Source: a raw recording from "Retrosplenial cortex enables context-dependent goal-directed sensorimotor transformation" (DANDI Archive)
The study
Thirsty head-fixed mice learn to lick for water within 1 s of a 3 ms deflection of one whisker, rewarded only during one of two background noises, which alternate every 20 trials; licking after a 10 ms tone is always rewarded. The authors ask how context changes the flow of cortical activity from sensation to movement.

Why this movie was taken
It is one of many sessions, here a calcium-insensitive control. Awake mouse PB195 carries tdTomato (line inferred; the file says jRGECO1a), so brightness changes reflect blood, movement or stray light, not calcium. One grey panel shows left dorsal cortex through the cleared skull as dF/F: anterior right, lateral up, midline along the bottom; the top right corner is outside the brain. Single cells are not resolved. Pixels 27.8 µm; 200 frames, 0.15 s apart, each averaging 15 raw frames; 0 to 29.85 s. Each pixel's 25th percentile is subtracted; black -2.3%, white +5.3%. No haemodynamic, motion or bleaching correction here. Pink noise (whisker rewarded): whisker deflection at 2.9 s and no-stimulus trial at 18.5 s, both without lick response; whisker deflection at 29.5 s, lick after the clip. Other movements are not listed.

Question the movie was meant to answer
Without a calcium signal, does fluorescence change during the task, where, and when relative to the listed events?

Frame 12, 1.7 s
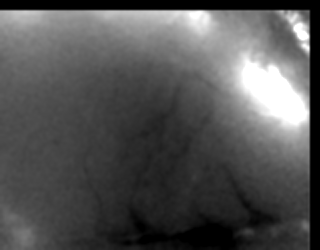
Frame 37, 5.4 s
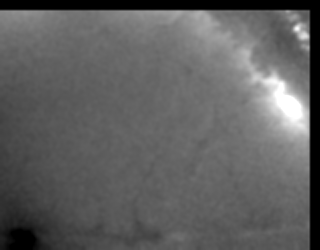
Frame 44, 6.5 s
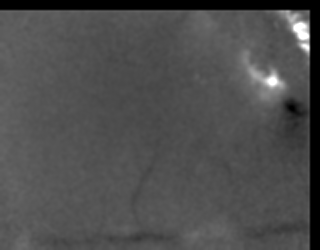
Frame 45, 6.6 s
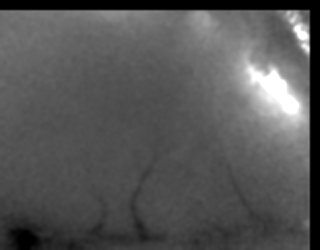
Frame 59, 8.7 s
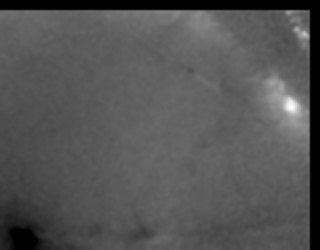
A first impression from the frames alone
Veins repeatedly go dark, then pale, about 0.8 to 1.5 s later. Seen: veins are dark at 1.7 s and pale at 2.5 s, dark at 6.6 to 6.8 s and pale by 7.4 to 7.7 s, and dark at 22.5 s and pale by 23.9 s. A weaker version follows 9.2 s. The anterolateral border has opposite signs at 6.6 and 22.5 s, so the venous sequence does not simply copy the border light. Inference: a movement may briefly back blood up into the veins, followed by overshooting drainage or better-oxygenated inflow. Published work reports an early haemoglobin fall in large draining veins during running (PMC11931294), but that does not establish this biphasic sequence. Not every event shows it: at 12.6 s the veins pale at once.

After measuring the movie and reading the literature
Brain surface veins keep darkening and brightening
In an awake mouse whose fluorescence cannot report calcium, three large veins on the brain surface swing between darker and paler than nearby tissue every few seconds, probably from changing blood content or oxygen, with no fixed dark-then-pale timing shown and the link to movement untested.

What could not be tested comes first: no body movement trace, second wavelength or raw image was available, so neither a movement trigger nor a blood mechanism is shown.

Blood absorbs the light that excites tdTomato and the light it emits, so a vein over a calcium-free brain acts as a changing shade. The first reader saw three draining veins go dark and then pale, repeatedly, and suggested blood backing up during movement and then overshooting.

The swings are real: 3 of 3 traced veins, and 5 of 5 tdTomato clips from two mice. Main-movie contrast runs from -0.33 to +0.64 %, veins agree (r 0.74-0.83), and lines drawn beside two of the veins vary far less. Vein profiles are single symmetric lobes and sideways shift explains 12 % of the variance here, although up to 83 % in one clip of the other mouse. Averaging and smoothing could not draw veins, but subtracting each pixel's 25th percentile decides which frames look dark.

The fixed sequence is not established. Frames 10-17 and 45-51 fit it well. After 9.2 s the veins only return to about zero, the 22.5 s dark phase is faint, and at 12.6 s paling comes alone. Five of 7 main rises take about 0.8-1.5 s, but scrambled traces do so 59 % of the time; over four clips 13 of 24 do, and 6 of 14 that cross zero. One clip exceeds chance at two of four thresholds, uncorrected. Contrast goes the predicted way in 22 of 40 light disturbances, with small positive means in two clips.

The preferred reading, about 55 %, is fluctuating venous blood content or oxygenation shared with nearby cortex. Its strongest rival is stray light, which is magnified over dark vessels: veins and flanks sit on the same side of their medians in 454 frames against 23, as that rival also predicts. The exceptions, such as pale veins with dim tissue near 16 s, argue for a venous component but are few. One wavelength cannot separate volume from oxygen, and fidgeting as driver is inference.

The passages read in the source paper use these mice only as response controls. The nearest paper opened, PMC11931294, reports that running first lowers and then raises haemoglobin in draining veins. Others opened report locomotion-linked oxygenation, fidget-driven haemodynamics and blood-driven changes in calcium-free fluorescence. What is left as new is an example in tdTomato fluorescence. A reversed initial sign during fidgets would be new, but is not shown; body-video onsets and a second wavelength would decide.

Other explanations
1. Stray or additive light, which raises dF/F more over dark vessels: about 30 % as main cause, raised after a check. For: vein and flank are on the same side of their medians in 454 frames and on opposite sides in 23 (four clips), and most rises have contrast/flank slopes of 0.25-0.6, as this rival allows; the midline surges too. Against: slopes reach 2.77 (main, 15.2 s) and 1.33 (other3, 25.0 s); at frame 108 flanks are -0.29 % while veins are +0.27, at frame 60 flanks are +0.57 and veins -0.08. These exceptions are few.

2. Displacement or defocus: about 10 % for the main movie. For: embossed vessel edges at 14.4-14.6 s; antisymmetric profile terms predict R2 0.83 in other2, 0.37 in other4 and 0.32 in other3. Against: R2 0.12 in main and 0.07 in other6; no opposite flank lobes. Axial motion cannot be excluded.

3. First reader's reading, movement backs blood up and drainage or oxygenated inflow overshoots: about 5 %. For: frames 10-17 and 45-51; 5 of 7 main rises within the window; the main average has an early dip, barely outside a pointwise band and before the trigger. Against: no excess over scrambled traces in main, pale at once at 12.6 s, no pale phase after 9.2 s, 22 of 40 proxy events only. Published running response starts with vein haemoglobin falling, not rising.

4. Task events: after 2.9 s contrast falls 0.50 to 0.09; around the 18.5 s no-stimulus trial it rises 0.07 to 0.27; it rises from about 0.11 to 0.33 in the last frames after the 29.5 s whisker deflection, when border light also jumps. Three events; untestable.

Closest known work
Nearest: PMC11931294 (opened). Awake head-fixed mice, 2343 locomotion events, optical spectroscopy: large draining veins show an early fall in total haemoglobin, then a rise. Same: vessel class, preparation, seconds scale. Differs: measured locomotion onset, multiple wavelengths, and, if volume dominates, the initial sign opposite to the first reader's sequence. Left as new: only an example of such veins fluctuating in tdTomato fluorescence; no new mechanism.
PMC6893036 (opened): locomotion raises cortical oxygenation; no vein sequence in passages read.
PMC12119086 (opened): calcium-free GFP signals follow blood absorption, attributed to haemodynamics; not draining veins or tdTomato.
PMC8802326 (opened): review; fidgets and arousal drive spontaneous haemodynamics, and veins respond passively to pressure.
PMC11023696 (not opened, abstract): vessel shadows in autofluorescence follow vasomotion.

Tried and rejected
- Special dark-to-pale delay: 13 of 24 rises in window against 44 % in scrambled traces, p=0.13 pooled. Repeated at four thresholds, only other6 rises above chance (p below 0.01 at 0.1 %, 0.04 at 0.25 %; uncorrected over 16 tests).
- Fast-rise asymmetry: derivative skew p 0.79 (main), 0.22, 0.05, and 0.02 (other3); the last goes towards the sequence.
- Movement-proxy average: 22 of 40 positive; small positive means in other2 and other3 (about 2 null SD, windows not preset). The proxy is stray light, so weak either way.
- Border light as cause: r -0.17.
- Sideways shift as cause: R2 0.12 in main; not rejected in other2 (0.83).
- Processing: 15-frame averaging, 0.8 px smoothing and percentile subtraction cannot draw vein-shaped swings, but the subtraction sets which frames count as dark, averaging blurs onset by up to 0.15 s, clipping affects the border, and a 30 s excerpt limits events.

